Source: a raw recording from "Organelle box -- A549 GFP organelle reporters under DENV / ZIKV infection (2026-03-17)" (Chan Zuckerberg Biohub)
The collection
Live A549 human lung adenocarcinoma cells, each well carrying one GFP-tagged organelle marker, were imaged in 3D on a spinning-disk confocal in two uninfected wells, a Dengue-virus well and a Zika-virus well. With this marker there are 18 uninfected, 9 Dengue and 8 Zika fields.
This movie: one field of uninfected control well A1, not picked for what it shows. Left, GFP-tagged NPM1, a nucleolus marker; right, label-free phase reconstructed from brightfield, one plane. Five frames, at 0, 6, 12, 18 and 24 h after the first; in infected wells filming began a few hours after virus was added, exact delay and dose not given. 0.353 µm per pixel. GFP is a maximum projection that may not span the whole cell depth, reduced in size and shown at gamma 0.7 with fixed contrast; the brightest parts can saturate. No correction for bleaching, drift or focus. Cells can move, divide or detach unseen between frames. Machine-predicted nucleus and membrane channels are not shown. Fields of one well may overlap and are not independent replicates.

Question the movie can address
What do the NPM1 signal and the cells' number, shape and position do over 24 h without virus, as a baseline for the infected wells?

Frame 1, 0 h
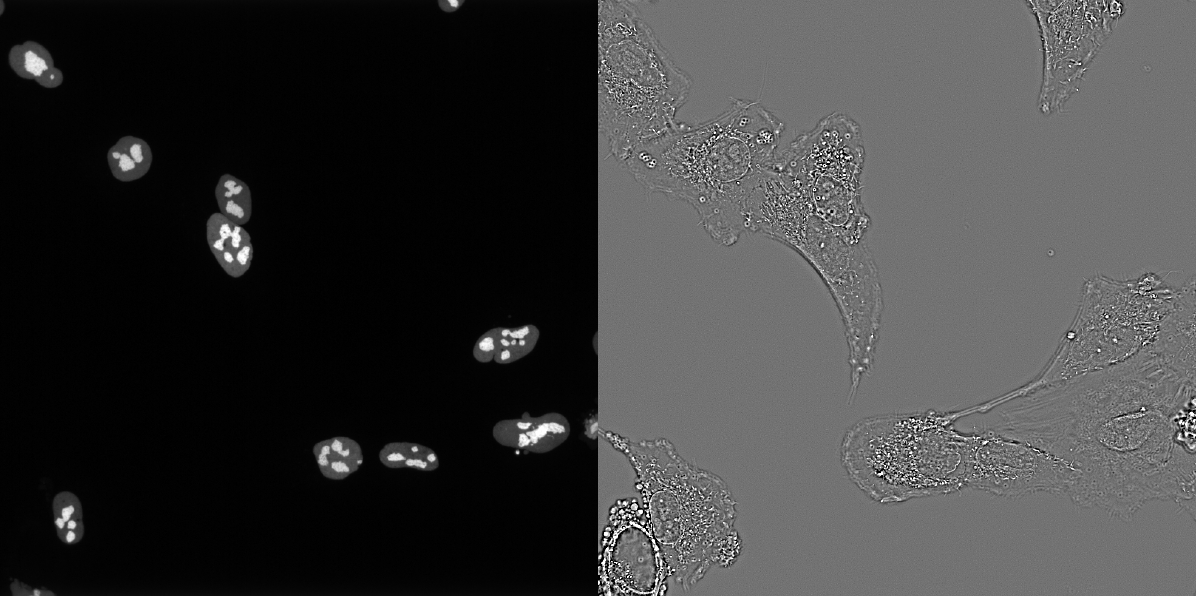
These are A549 lung carcinoma cells carrying GFP-tagged NPM1, a protein of the nucleolus's outer granular component, where ribosomal subunits are assembled. Work elsewhere shows that NPM1 joins the nucleolus by condensing with rRNA and arginine-rich proteins into liquid-like bodies (PMC4786410), exchanges with a nucleoplasmic pool, and disperses when nucleoli disassemble in mitosis or under some stresses. Its distribution therefore reports on nucleolar organisation, though not directly on ribosome output. This virus-free well asks how much nucleoli and cells change over 24 h on their own.

At the start, the clearly visible nuclei are in interphase: NPM1 is concentrated in anything from one large, lobed nucleolus to about six per nucleus, several-fold brighter than the nucleoplasmic pool, with little in the cytoplasm. The lobed shapes probably reflect nucleoli that have fused or stay tethered to chromatin. Nuclear shape already varies without infection; one nucleus is deeply cleft or is two overlapping nuclei, and others carry small buds or possible micronuclei, plausible in a cancer line with unstable chromosomes.

The cells are sparse, spread and attached, covering a little under 40% of the substrate, some with long tapered tails suggesting migration. A refractile, granular cell at the right edge with ragged NPM1 signal may be dying, and a thick-rimmed, vacuolated profile at lower left, with no NPM1-positive nucleus inside its rim, also looks abnormal.

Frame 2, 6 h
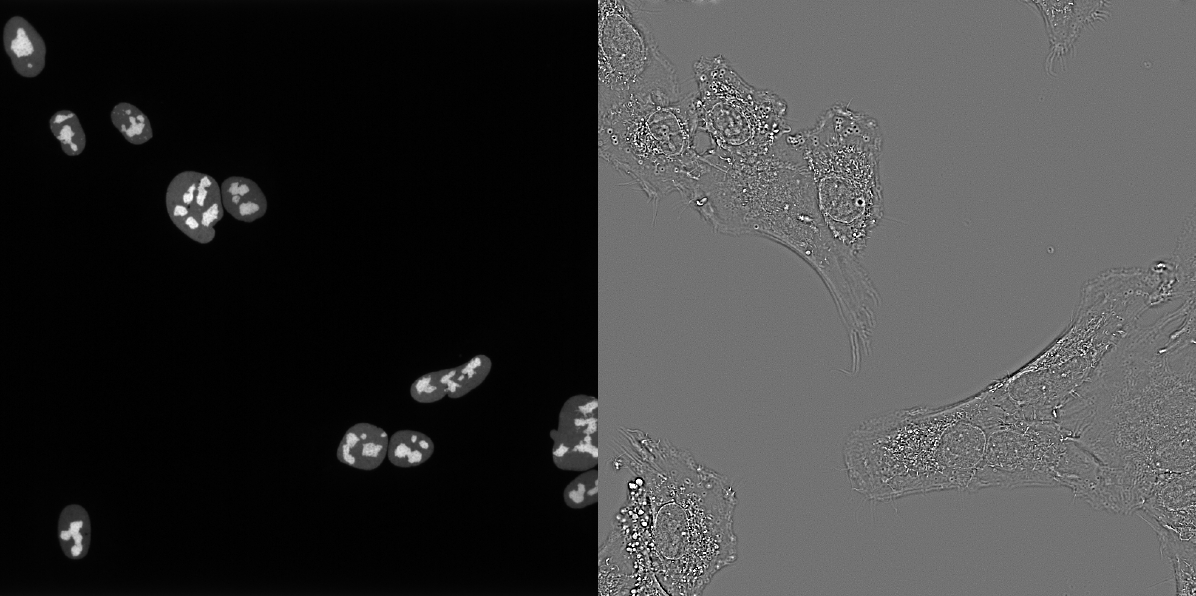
Without virus, the cells migrate and remodel while nucleolar organisation holds: NPM1 stays concentrated in lobed bodies above a nucleoplasmic pool. In the central upper pair, the nuclei swing around each other, yet the larger keeps about five nucleoli and the brighter NPM1, though it now bulges at one end. In the lower pair, one elongated nucleus rounds up and abuts its neighbour as its two largest nucleoli come into contact, by coalescence or merely by overlap in projection.

The cleft nucleus travels about its own length, some 23 µm, into its cell's tapered extension and stretches. Its halves move together within a continuous outline, favouring one lobed nucleus over two. Cytoskeletal forces probably drive this.

At upper left, two nuclei of about 130 µm² now lie where one of about 175 µm² was. They match each other in size and share its nucleoplasmic NPM1 level, so they are probably daughters of an unseen division with nucleoli already rebuilt, though a neighbour could have migrated in. The refractile right-edge cell and the thick rim at lower left are gone, by detachment or movement out of view; large refractile vesicles persist at the lower-left site, so that abnormal cell or its remains may still be there.

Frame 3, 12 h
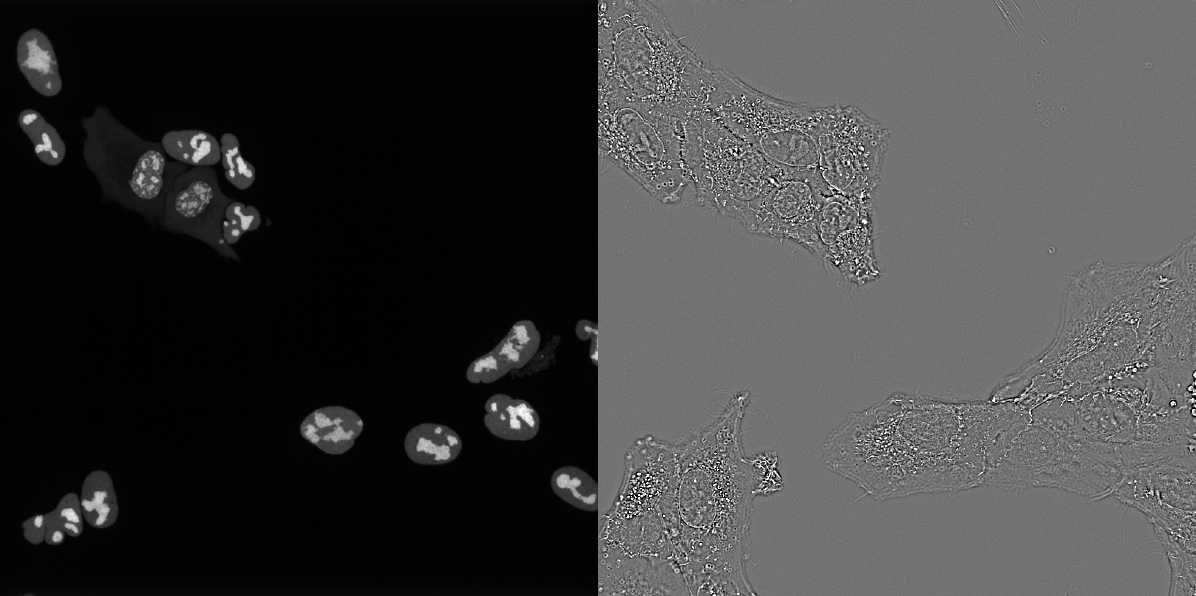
At least one cell has just divided: two adjacent sister-like nuclei in the upper cluster hold NPM1 in many small grains rather than a few lobed bodies, and the cytoplasm around each glows faintly. A thin dim line between the two glowing territories suggests the sisters have already separated. About a third of the pair's NPM1 signal lies outside the nuclei. In other cells, mitosis releases NPM1 into the cytoplasm, then early-G1 nuclei re-import it and gather prenucleolar bodies into new nucleoli. Stress could also disperse NPM1, but the compact nucleoli of immediate neighbours argue against a field-wide cause.

The large nucleus with about five nucleoli is no longer recognisable, making it a likely mother. It had the cluster's largest nucleus and a brighter nucleoplasm than its neighbours, and the grainy pair keep a raised nucleoplasmic level. Three nuclei there have become five, so a second division or an arrival is also needed; the two small nuclei at the cluster's edge may be older daughters. The cells now pack together, and the long tail has retracted.

In the lower pair, now separated, the right nucleus keeps one continuous nucleolar mass plus two small bodies, favouring coalescence over overlap. The cleft nucleus stays intact but broadens, supporting a single lobed nucleus. At the lower-left and right edges, further nuclei with compact nucleoli have appeared, at least some probably by migration into view.

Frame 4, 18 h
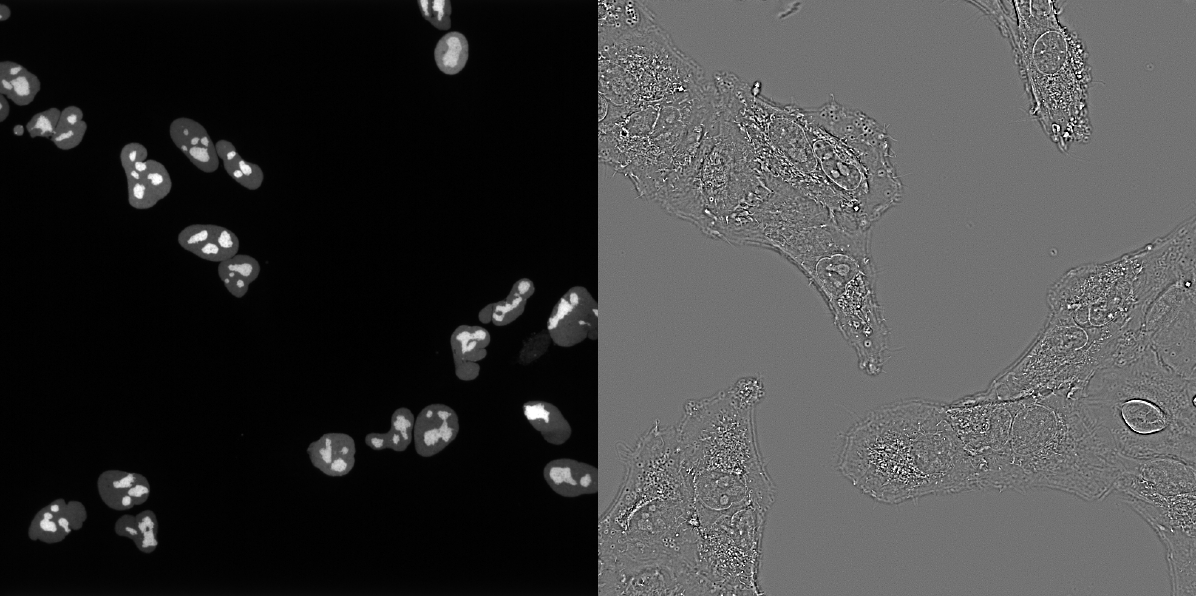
The newly divided cells have rebuilt their nucleoli. Five nuclei still occupy the upper cluster, but none is grainy and the cytoplasmic NPM1 glow has gone; the likely daughters, recognisable by position, now hold a few compact nucleoli each. Their nuclei have grown from about 120–155 to 200–270 µm², and their combined nuclear NPM1 signal has more than doubled. This supports mitotic exit over stress at 12 h: NPM1 was probably re-imported as prenucleolar material gathered around rDNA, with new synthesis possibly adding to it.

On the right, the single cleft nucleus has been replaced by two smaller, deeply lobed nuclei with equal nucleoplasmic NPM1. They are probably daughters of another unseen division, though a binucleate cell coming apart or a moving neighbour would look similar. Some lobes lack nucleoli yet hold nucleoplasmic NPM1.

In the lower pair, the left nucleus is smaller, and a small, irregular, two-lobed nucleus lies between it and its partner. The newcomer's nucleoplasm is clearly dimmer than the left nucleus's, so an arriving neighbour fits better than a division of that cell. In the flat cell at far right, the field's brightest nucleolus sits at one end of a small nucleus with a sharply refractile outline, perhaps rounded up or compressed.

Cells also enter from the top edge, so the count is not a proliferation rate. One of their nuclei has about twice the usual nucleoplasmic NPM1 and nucleoli only about twofold brighter than it, an interphase nucleus with weak partition. Stress can shift NPM1 this way in other cells (PMC5133708), but the cause here is unknown.

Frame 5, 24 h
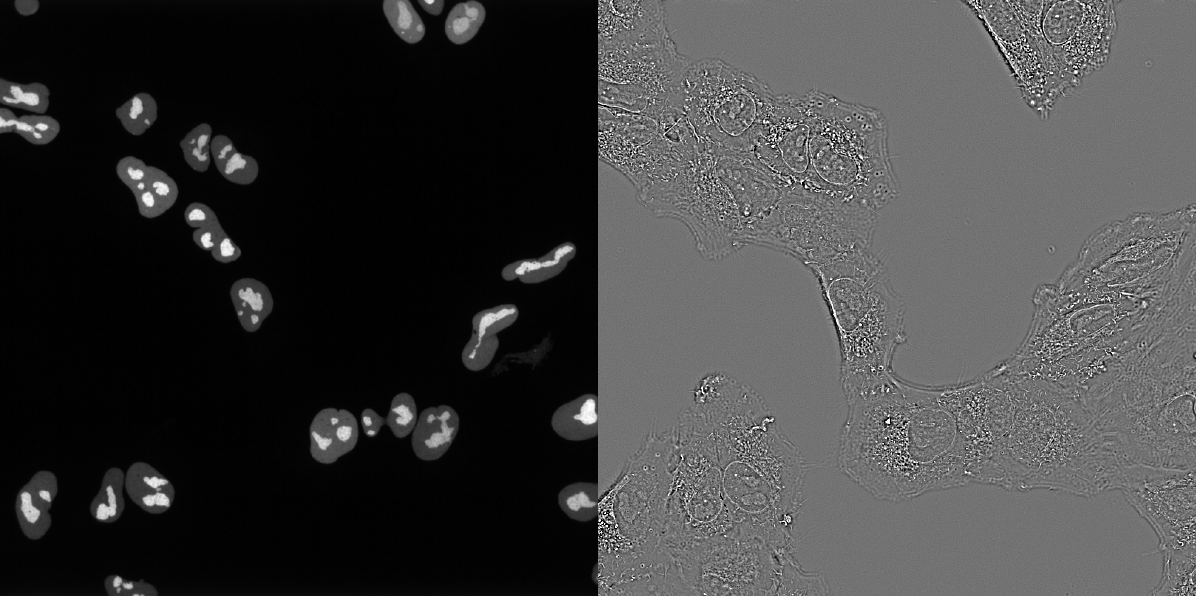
The cells close gaps between groups while most interphase nucleoli stay compact and deform with their nuclei. The upper cluster's tapered cell now touches the right-hand group, and the smooth concave edge at the junction suggests tension, probably from contractile actin. The cluster gains a sixth nucleus. One of its two upper nuclei may have divided unseen, since the dim, small newcomer and a now shrunken neighbour would together account for it; arrival from the brighter left-edge group remains possible.

On the right, the two deeply lobed nuclei become smoother and longer as their cells elongate. Their nucleoli draw into long strands, one threading into a lobe, consistent with viscoelastic bodies tethered to chromatin.

The small nucleus between the former lower pair narrows into two unequal bodies, about 110 and 50 µm², joined by a thin, faintly NPM1-positive neck. The larger body holds one nucleolus and the smaller two. This could be a lobed nucleus pinching or a bridge left by faulty division; the bridge would concern this cell's own history and does not show where it came from.

A nucleus cut by the right edge carries the field's brightest nucleolus close to where the sharply refractile one lay, so it is probably the same nucleus, no longer compact. No mitotic or grainy pattern is evident, but two neighbouring top-edge nuclei now share a raised nucleoplasmic NPM1 pool and low nucleolar contrast. They are possibly daughters of the similar nucleus at 18 h. Over 24 h, this field's virus-free baseline includes division, migration, marked nuclear deformation and uneven NPM1 partition.

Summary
NPM1 concentrates in nucleoli, where ribosomal subunits are assembled, above a weaker nucleoplasmic pool. In most interphase nuclei this partition persists, nucleoli staying roughly three to six times brighter than nucleoplasm, while cells migrate, divide and crowd. At 0 h the cells are sparse, with one to about six lobed nucleoli per nucleus. By 6 h, cells and nuclei have moved and changed shape, and one upper-left nucleus has probably become two. At 12 h, two adjacent nuclei contain scattered NPM1 grains within faintly NPM1-positive cytoplasm, most likely sisters that have just left mitosis; a large, bright nucleus that vanished is their likely mother. By 18 h the likely daughters have larger nuclei with compact nucleoli, more than twice the nuclear NPM1 signal, and no cytoplasmic glow. Mitosis itself was not filmed, but this fits NPM1 re-import and nucleolar reassembly, as known from other cells. At 18 h two smaller, deeply lobed nuclei replace one long cleft nucleus on the right, probably after another division; by 24 h the likely same nuclei are longer, with strand-like nucleoli. The upper and right-hand groups then join beneath a smooth concave edge, probably under contractile tension. Nuclei here change shape without visibly dispersing their nucleoli; adhesion and cytoskeletal force are the likely cause.

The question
The movie answers this partly. Every frame shows compact interphase nucleoli. Grainy dispersal appears only at 12 h, in two probable daughters. Separately, one top-edge nucleus at 18 h and two at 24 h have a raised nucleoplasmic pool and nucleoli only about twofold brighter; similarly pale nuclei occur in another field of this well and a few in the second uninfected well. A raised nucleoplasmic pool alone is therefore not a sign of infection, and infected wells should be compared by cell-cycle stage and cell by cell. Visible nuclei, including partial ones, rise from roughly 11 at 0–6 h to about 15 at 12 h, 22 at 18 h and 24 at 24 h, and cell cover from just under 40% to about 55% of the field. Probable division contributes, but cells also enter at the edges, so this is not a growth rate. Cells remain spread, migrate and form larger contacts, while nuclei become round, lobed or elongated. Saturation, projection and edge-cut nuclei limit intensity comparisons. One field with 6 h gaps cannot give the well's variability.

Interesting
1. At 18–24 h, a small two-lobed nucleus in the lower group becomes two unequal, nucleolus-containing bodies apparently joined by a thin, faintly NPM1-positive neck. It could be a chromatin bridge after faulty division or a pinched lobed nucleus; nuclear buds elsewhere arise from bridges or during interphase (PMC2851613). Moderately sure of the shape, unsure of the cause. Test with minutes-scale imaging of DNA and lamin.

2. On the right, nucleoli lengthen with their nuclei between 18 and 24 h. Force may reach nucleoli through chromatin, or nucleoli may fuse in confined space; in keratinocytes, limited adhesion promotes nucleolar fusion through the actin-linked nucleus (PMC8981897). Fairly sure of the shape change, less of cell identity. Test with frequent 3D imaging, confined micropatterns and myosin inhibition, with a ribosomal RNA synthesis readout.

3. A faint, ragged extranuclear patch of about 90–100 µm² lies near the right-hand group at 12, 18 and 24 h, absent there at 0 and 6 h. It keeps nearly the same place and one bright dot while nuclei move around it, so it is probably one object. It could be remnants of a dead cell, perhaps taken up by a neighbour, or autofluorescence. Confident it recurs, not that it is NPM1. Test with z-stacks, untagged controls, anti-NPM1 and lysosome staining.

